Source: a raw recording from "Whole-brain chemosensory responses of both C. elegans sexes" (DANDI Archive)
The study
Adult C. elegans hermaphrodites and males (NeuroPAL strain, GCaMP6s in all neuronal nuclei) are held in a U-shaped microfluidic trap. Food, pheromone, odour, salt, osmotic and toxic cues flow past the nose in random order, each for about 15 s followed by 45 s of buffer, to compare chemosensory responses across the brain between the sexes.

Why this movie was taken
It is one recording of many, not chosen for what it shows. This adult male gets the flow-switch control: plain buffer delivered at 15.0 to 30.1 s, with buffer before and after, its first presentation in the recording. Left panel: whole field, head on the right (nose up), tail on the left, mid-body out of view; green is GCaMP6s (brighter means more calcium), magenta a calcium-insensitive red marker of neuronal nuclei. Small specks along the body can be gut autofluorescence. Right panel: the same head enlarged 2x, GCaMP6s alone in gray. Spinning-disk volumes, 23 planes, maximum projection, so depth is lost and nuclei can overlap. 160 frames over 59.77 s, about 0.38 s apart; 0.4 µm per pixel (left panel). Fixed contrast; motion and bleaching uncorrected. Individual neurons are not labelled.

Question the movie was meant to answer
What, if anything, changes in neuronal calcium in head and tail before, during and after a switch of flow to plain buffer?

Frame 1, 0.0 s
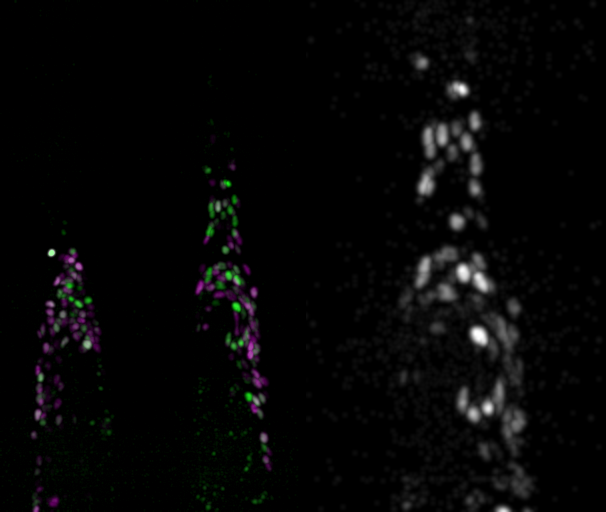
The nervous system of an adult male *C. elegans* is sampled in steadily flowing buffer, 15 s before the valve switches. Males have about 387 neurons, many of the sex-specific ones in the tail. In the head, amphid and other sensory neurons extend dendrites to the nose and pass signals through the nerve ring to interneurons and motor neurons. Activity opens voltage-gated calcium channels, and nuclear GCaMP6s reports the calcium rise in each cell body with some delay. The coming switch replaces buffer with buffer, so it should carry no chemical message. A locked calcium response would point to flow or pressure sensing, but only if the calcium-insensitive marker stays level, because flow can also push the body and change how well each nucleus is caught in depth. Unlocked changes could reflect ongoing internal activity.

Neuronal nuclei form an anterior group near the nose, a denser set of ganglia behind it, and a file along one side of the body, probably ventral ganglia and nerve cord. The few nuclei farther back between the body walls are probably pharyngeal neurons. GCaMP6s is uneven: several ganglion nuclei are bright while neighbours are dim, and the tail has its own mixture, with one very bright nucleus near its tip. Some of these may hold high calcium, but reporter expression also differs between cells, so only changes over time can reveal activity.

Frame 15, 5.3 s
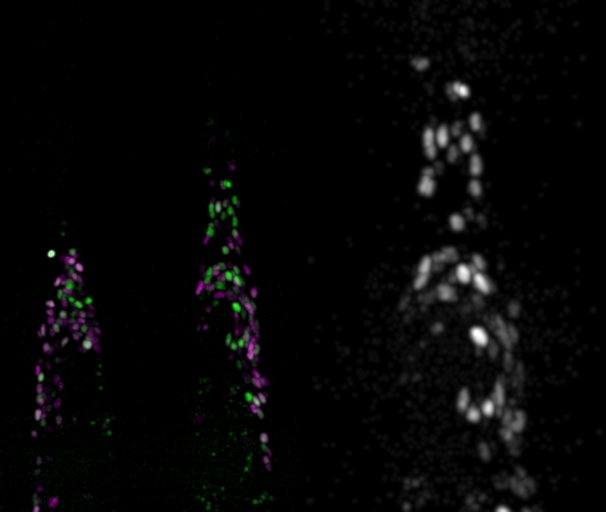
The male's nervous system stays close to its starting pattern, with no coordinated calcium rise in head or tail. The unsaturated ganglion nuclei and the anterior group hold nearly steady for five seconds. Steady GCaMP6s fits sustained calcium, but could equally be high reporter expression in a quiet cell. The tail-tip nucleus and the brightest mid-ganglion nucleus are at the display limit, so their steadiness says little.

Two faint nuclei do fade: one at the outer edge of the head ganglia, on the side of the ventral file, and one tucked inside the ganglia on the other side. Each loses roughly a quarter of its GCaMP6s, and the calcium-insensitive marker falls by about a fifth in the same cells. Calcium cannot dim that marker, so these neurons are probably sliding out of the imaged depth, perhaps with some bleaching. At the very end, the tail tip jerks about 0.3 µm toward the body, as if a tail muscle had begun to contract. The valve has not switched, so both are part of the pre-switch baseline.

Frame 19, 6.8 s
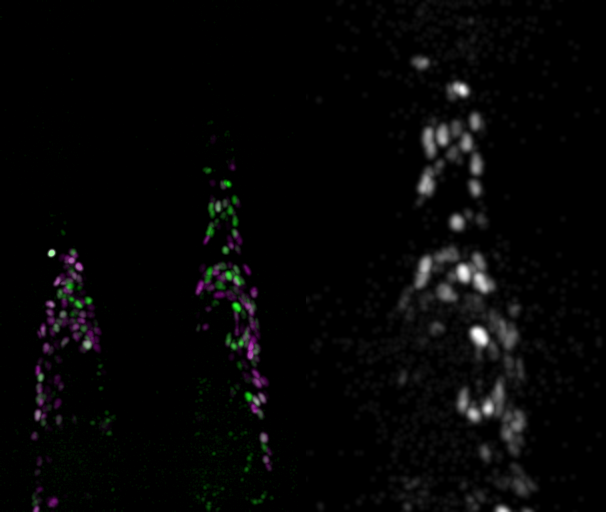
The male's tail makes a brief twitch while neuronal calcium stays quiet. From 5.3 s the tail tip is pulled about 0.4 µm toward the body and springs back in under a second, while the head barely moves. This is probably a small contraction of tail muscles, though muscle itself carries no reporter here. One nucleus on the outer flank of the tail brightens about threefold in GCaMP6s and equally in the calcium-insensitive marker, then fades over about a second. It is therefore carried into the imaged depth by the twitch, and need not have fired. No other tail nucleus clearly follows the twitch, so the motor neurons behind it are not identified.

In the head, the moderately bright ganglion nuclei and the anterior group keep nearly the same GCaMP6s level. The dim outer nucleus on the ventral-file side declines a little further, again together with the marker. With the switch still about eight seconds away, the baseline is steady in the clearly visible head neurons.

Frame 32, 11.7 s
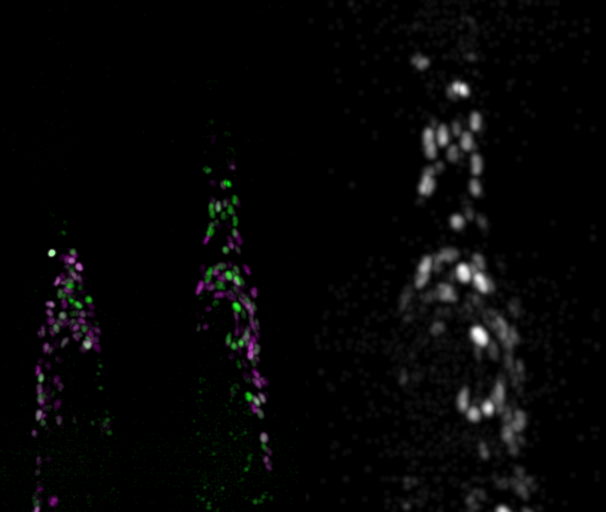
The male's nervous system remains in its quiet baseline for another five seconds, and no clearly visible head or tail neuron shows a calcium rise or fall of its own. The moderately bright ganglion nuclei, the arc of nuclei behind them and the anterior group hold their GCaMP6s levels, so calcium entry and removal are probably near balance in these cells, whether they are silent or steadily active. In other recordings of confined worms, groups of interneurons and motor neurons switch activity together over tens of seconds. No such switch is visible here, though about 12 s is too short to rule one out. The tail stays calm after its twitch.

The dim outer nucleus on the ventral-file side keeps declining, by another sixth or so, and the calcium-insensitive marker declines with it. That favours a slow drift of this neuron out of the imaged depth over falling calcium. With about three seconds left before the switch, the baseline is stable enough for a strong flow-locked response to stand out.

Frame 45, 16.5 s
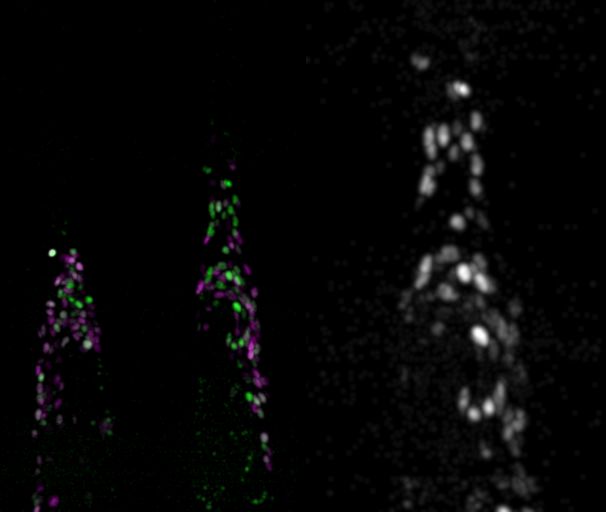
The male is pushed as the buffer pulse begins, but his neurons show no clear calcium response. Within the first second after the valve switches at 15.0 s, head and tail shift together by about 0.1 µm, sideways in the same direction. Two ends of one folded animal moving alike points to pressure on the body or its trap, and not to a muscle movement by the worm. The anterior group and the moderately bright ganglion nuclei keep almost the same GCaMP6s level. If the flow had strongly opened mechanosensitive or voltage-gated channels, some nuclei might already have begun to brighten, though fluid takes time to reach the nose and calcium takes time to build up in the nucleus.

One very faint nucleus beside the lone one between the anterior group and the ganglia brightens by about a third from 15.8 s. The calcium-insensitive marker also rises there by about a tenth, so at least part of this comes from the new position of the head. Faint nuclei along both edges of the ganglia change outline, which fits the same small shift. The dim outer nucleus shows no rise at the switch.

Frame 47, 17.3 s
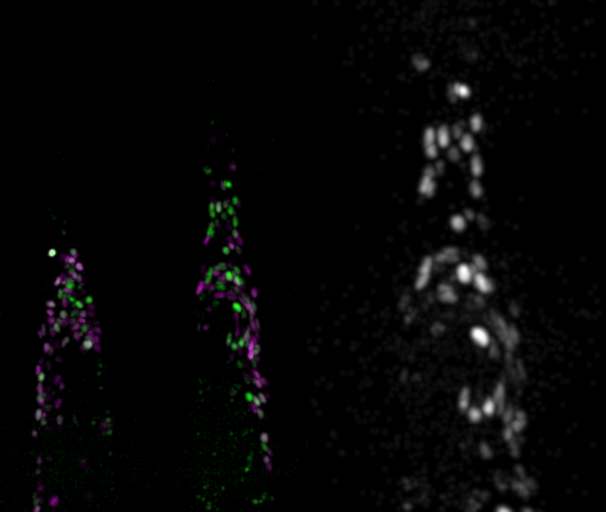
The male's nervous system still shows no clear calcium response 2.3 s after the switch. The moderately bright ganglion nuclei and the anterior group keep their GCaMP6s levels. In other work, sensory neurons change activity within about a second of a bacterial cue reaching the nose (PMC13661047), so the continued quiet makes a large, fast flow or pressure response less likely. It does not exclude a weak or delayed one.

The anterior group and the ganglia rock back together by 0.10 to 0.15 µm while the tail stays put, so the head moves as a unit, through slight muscle tone or passive settling under flow. At the back of the anterior group, one nucleus on the ventral-file side dims by about 15% within a single volume at 16.5 s and stays down, and its marker barely changes. A small fall in calcium is possible. But nuclear GCaMP6s usually fades over seconds, so this abrupt step fits a shift in position better.

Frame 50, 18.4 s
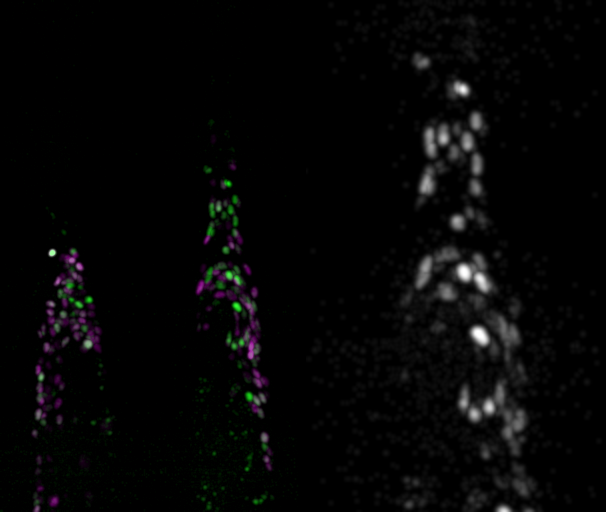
The male's nervous system still shows no clear calcium response 3.4 s after the switch. The moderately bright ganglion nuclei, the anterior group and the cluster behind them keep their GCaMP6s levels. Each extra second of quiet makes a strong sensory response to the flow change less likely, as expected if the new stream carries no chemical cue. Slow or small responses remain possible, as does activity confined to neurites.

The anterior group and the ganglia slide back toward the nose together by about 0.15 µm, undoing the rock of the previous second, while the sideways shift that came with the flow persists. A faint nucleus inside the ganglia, on the side opposite the ventral file, dims by about a third between 17 and 18.4 s. Its marker is very weak but falls too, so the neuron is probably displaced in depth by the flow rather than silenced. The timing, within seconds of the switch, makes it worth following.

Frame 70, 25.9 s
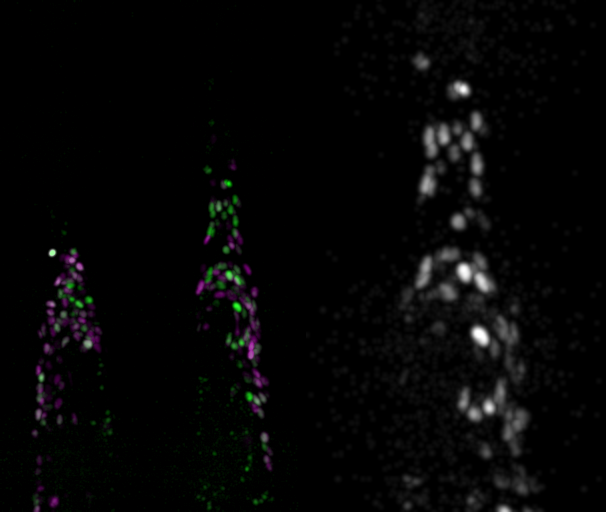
The male's body stays displaced while the pulse flows, and several nuclei carry small, sustained brightness changes that a displacement explains better than calcium. The faint interior nucleus stays about 30% below its baseline. The nucleus nearest the nose on the side opposite the ventral file is about 15% dimmer, and the very faint one beside the lone nucleus is about a third brighter. In these cells the calcium-insensitive marker changes in the same direction, so depth has probably shifted. The nucleus at the back of the anterior group also stays about 15% down without a matching marker change, so a weak flow effect on its calcium cannot be excluded. Most moderately bright nuclei are within about 10% of their earlier level, and no large calcium rise appears 10.9 s after the switch.

At 21.4 s the tail twitches again, 16 s after the first time: its tip is pulled about 0.4 µm toward the body and released within a second. The flank nucleus again brightens about threefold in both signals and fades by 23.3 s. This comes 6 s into the pulse, so nothing ties it to the valve. The end of the pulse, at 30.1 s, will test whether neurons respond to flow switching off.

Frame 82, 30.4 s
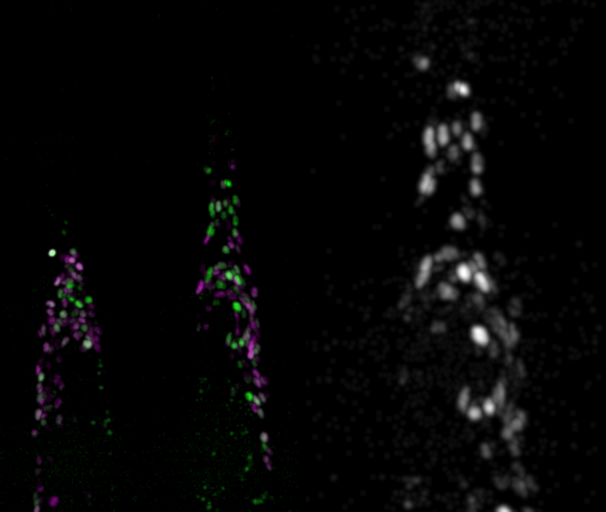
The male's nervous system reaches the end of the buffer pulse without a clear calcium response in head or tail. The moderately bright ganglion nuclei, the anterior group and the rear cluster stay within about 10 to 15% of their pre-switch GCaMP6s levels, so the whole pulse passes without the strong rise expected of neurons driven by a new cue. The small brightness changes that appeared with the flow persist to its end.

In the first volume after buffer returns, head and tail jump sideways together by about 0.1 µm, the reverse of their shift at the start. The dimmed nucleus at the back of the anterior group recovers in that same volume. A recovery that fast and that exactly matched to the movement supports a mechanical cause, and makes a calcium fall during the pulse less likely. At only about 0.3 s after the valve, it is too soon for nuclear calcium to reveal an off-response.

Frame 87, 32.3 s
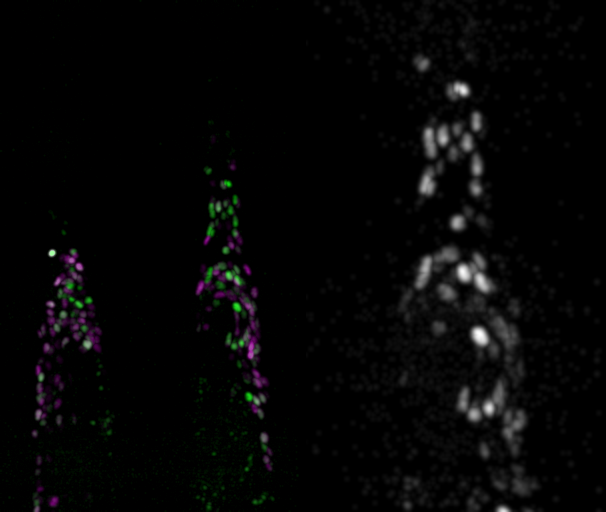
The male's body settles back after the flow returns to the original stream, and his neurons show no clear off-response 2.2 s later. The faint interior nucleus regains its baseline by about 32 s. The dimmed nucleus near the nose and the brightened one beside the lone nucleus are also back, all within a second or two of the body moving. Their return with position confirms that most of the pulse-long changes came from displacement.

The moderately bright ganglion nuclei, the anterior group and the rear cluster keep their GCaMP6s levels. In other work, the AWC odour neurons raise calcium when an odour is removed (PMC3426523). Here there was no cue to remove, so those cells probably have nothing to signal, and the switch evokes no strong, fast calcium response at either edge of the pulse. A slower or weaker off-response is still possible. The dim outer nucleus on the ventral-file side is fainter than before the pulse, in step with its calcium-insensitive marker.

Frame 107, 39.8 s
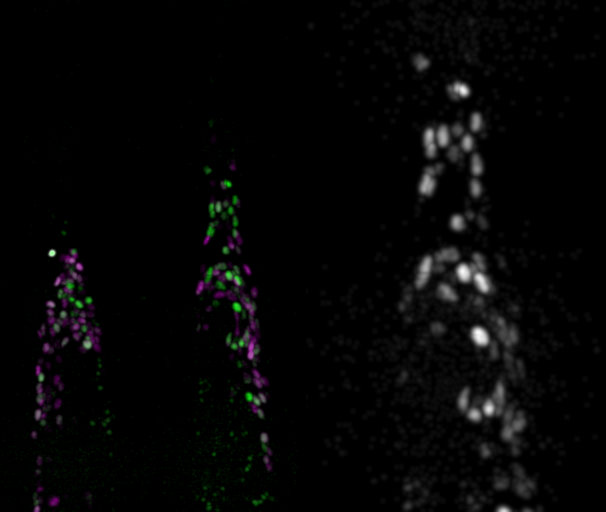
The male's nervous system stays quiet for almost 10 s after the valve returns to the original buffer stream, so a slow off-response is now also unlikely in the clearly visible nuclei. The moderately bright ganglion nuclei, the anterior group and the rear cluster lie within about 15% of their earlier GCaMP6s levels, as expected if neither edge of the pulse strongly drives chemosensory or flow-sensing neurons. No group of neurons switches activity together either.

The tail twitches a third time at 32.7 s, again pulling its tip about 0.4 µm toward the body and flashing the flank nucleus in both signals. It follows the flow change by under 3 s, but the earlier twitches had no such link, so the timing may be chance. The dim outer nucleus in the head keeps fading with its marker, which fits a slow drift of the body in depth. A sharp spot beside the lone nucleus between the anterior group and the ganglia fills a single volume at 36.1 s. It is too brief for nuclear GCaMP6s, which usually decays over seconds, and a similar one-volume spot lies outside the animal at 33.8 s, so both are probably detector events, not firing.

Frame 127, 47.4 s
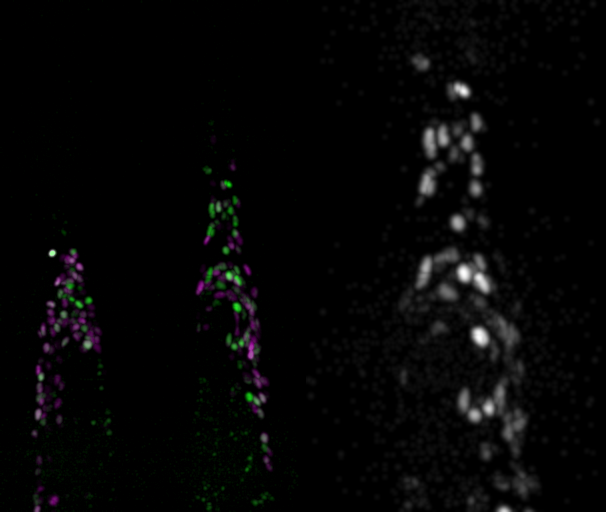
The male's nervous system stays in the same quiet state 17.3 s after buffer returned, with no late calcium response and no coordinated change in head or tail. The moderately bright nuclei of the anterior group, the ganglion arc and the rear cluster are the most informative here. They are typically about 7% below their pre-switch GCaMP6s level, and the calcium-insensitive marker has dimmed by a similar amount, so slow bleaching or drift explains this without a change in calcium. The brightest mid-ganglion nucleus and the tail-tip nucleus are at the display limit, so a small further rise in them could be hidden.

The head is still drifting slowly in depth. The dim outer nucleus is now at less than half its starting brightness in both signals, while a faint nucleus far back in the ventral file brightens in both. At 45.9 s the tail twitches a fourth time, and the flank nucleus flashes in both signals as before. The gaps so far are 11 to 16 s, so the twitch recurs loosely and is not paced by the valve.

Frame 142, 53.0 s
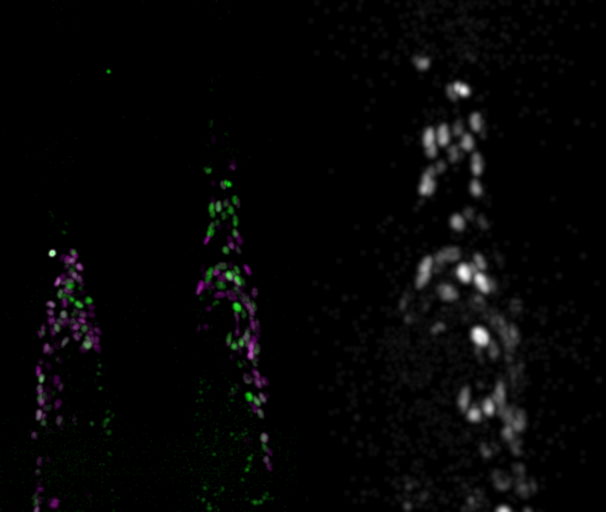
The male's nervous system stays in the same quiet state 22.9 s after buffer returned, with no delayed calcium response and no group of neurons changing together. The moderately bright nuclei of the anterior group, the ganglion arc and the rear cluster are typically about 8% below their pre-switch GCaMP6s level, and the calcium-insensitive marker has also dimmed. Mild bleaching and drift therefore run through the minute. A slow calcium rise of a few percent could be masked by them, but a large one could not.

The faint interior nucleus is brighter in a single volume at 48.1 s, then back at its usual level, too brief for a nuclear calcium transient. A very faint nucleus along the side opposite the ventral file is near the noise level throughout. In the tail, nuclei of the ventral file slide by about 0.2 µm from 50 s, a small body movement without a matching calcium change. A sharp spot well outside the animal at 53.0 s cannot be neuronal, which supports reading the similar spot at 36.1 s as a detector event.

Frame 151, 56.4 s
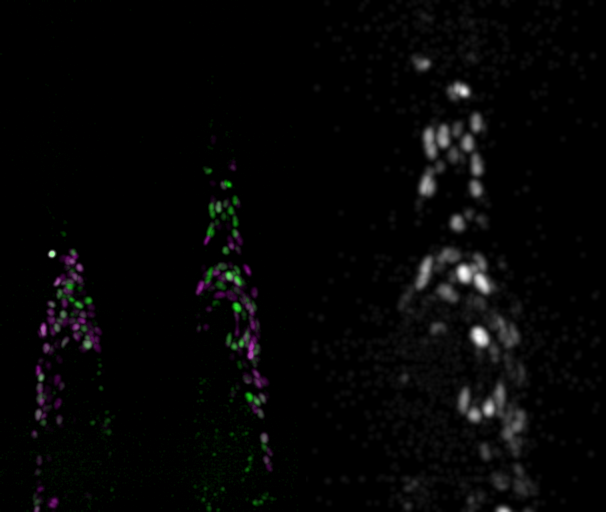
The male's tail twitches a fifth time while the neurons stay quiet, 26.3 s after buffer returned. From about 55.6 s its tip is again pulled about 0.4 µm toward the body, and the flank nucleus brightens about threefold in GCaMP6s and equally in the calcium-insensitive marker. A calcium change would not brighten that marker, so the twitch carries this neuron into the imaged depth. The gaps between twitches have run from 10 to 16 s. That is much shorter than the 50 to 60 s defecation cycle known in other work (PMC4657007), so this is probably a separate, small tail contraction.

The moderately bright nuclei of the anterior group, the ganglion arc and the rear cluster show no rise beyond their slow fade, so calcium entry and removal probably remain balanced in these cells. No tail nucleus clearly changes calcium with the twitch, and the neurons or muscles that drive it remain unknown. The faint interior nucleus wavers without a trend.

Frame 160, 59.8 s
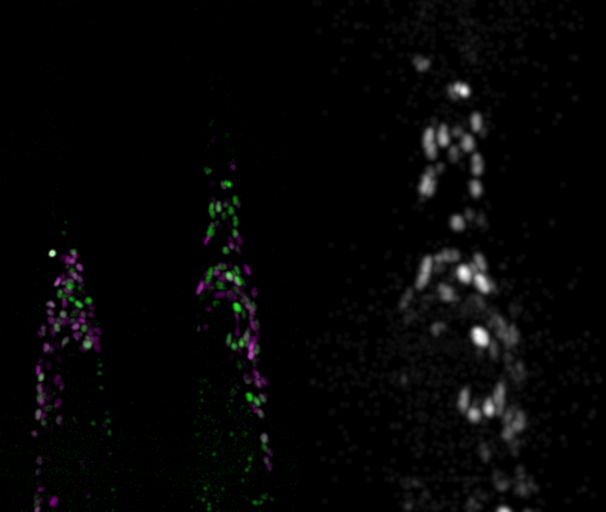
The male's nervous system ends the minute about as quiet as it began, 29.7 s after buffer returned. The moderately bright nuclei of the anterior group, ganglion arc and rear cluster are typically 10% below their pre-switch GCaMP6s level, much as the calcium-insensitive marker is, so mild bleaching and drift explain most of the fall. In the tail, the flank nucleus is dim again after the fifth twitch. The dim outer nucleus in the head has lost about 60% of its brightness in both signals since the start, so it has probably drifted out of the imaged depth rather than fallen silent.

Across the recording, neither edge of the buffer pulse evokes a clear calcium change, and no group of neurons switches activity together. The flow did push head and tail by about 0.1 µm for as long as it lasted, and some nuclei changed brightness by 10 to 40% with it, mostly in both signals. Sensory neurons probably received no new chemical message. Weak, neurite-confined or display-saturated signals could be missed, and one presentation in one male cannot rule out flow responses generally. Real cues in this animal should therefore evoke larger changes than these, without a matching change in the marker, before they count as responses.

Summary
In this male, sensory neurons at the nose and in the tail pass signals to interneurons and motor neurons, and nuclear GCaMP6s reports the calcium that enters when these cells become active. From 0 to 15 s the clearly visible neurons held a quiet baseline. When the flow switched (15.0 to 30.1 s), head and tail shifted together by about 0.1 µm, and they moved back within a second or two of its end. Several nuclei brightened or dimmed by 10 to 40% for just that time, mostly together with the calcium-insensitive marker, so displacement in depth explains most of it. No neuron showed a large calcium change of its own. Over the minute the moderately bright nuclei faded by about 10%, as the marker did, which fits mild bleaching and drift. Five times, at intervals of 10 to 16 s, the tail tip was briefly pulled about 0.4 µm toward the body, probably by small muscle contractions.

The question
The movie answers the question partly. It shows no clear calcium change in head or tail locked to either edge of the pulse, although brightness itself does change. The frames from 15.0 to 18.4 s show the onset, 25.9 s the sustained shift, and 30.4 and 32.3 s its reversal. The frames at 47.4 and 59.8 s show no late or slow off-response in the clearly visible nuclei. One nucleus at the back of the anterior group dimmed by about 15% during the pulse without a matching marker change. It recovered in a single volume as the body moved back, so a mechanical cause is more likely than calcium, but this is not settled. The same comparison of the two signals does reveal large calcium changes in worms given sorbitol or pheromone. A strong response here is therefore unlikely. Weak responses are not excluded, because nuclei overlap, some are near the noise or the display limit, neurite signals are not seen, and the middle of the body is out of view. This is also one presentation in one animal.

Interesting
First, the tail twitched at about 5.3, 21.4, 32.7, 45.9 and 56 s, and each time a flank nucleus flashed in both signals as it entered the imaged depth. The rhythm is too fast for the defecation cycle of 50 to 60 s (PMC4657007). Spurious contractions of the male sex muscles are one candidate, since dopamine normally restrains them (PMC3499252). Confidence in the twitch is high, but low in its cause. A muscle calcium reporter, or removal of the sex muscles or tail motor neurons, would test it.

Second, a buffer switch alone displaces the animal and produces brightness steps that could pass for neuronal responses. Motion artefacts shared by both signals are well known (PMC9518861). The dim outer nucleus is a slower case: it lost about 60% over the minute in GCaMP6s and marker alike, so it probably drifted in depth, with moderate to high confidence. Tracking both channels in 3D in the raw volumes, over repeated buffer switches, would separate movement from calcium.

Third, no group of neurons switched activity together for a minute, although such switches are common in other recordings of confined worms. The male may be in one lasting network state, between switches, or in a sleep-like state such as the one described for worms in microfluidic chambers (PMC6834590); confidence in any of these is low. The tail twitches do not exclude sleep, because brief twitches also occur during it (PMC7939084). A longer recording with named command interneurons and the sleep neuron RIS would tell, and a real cue would test arousability.

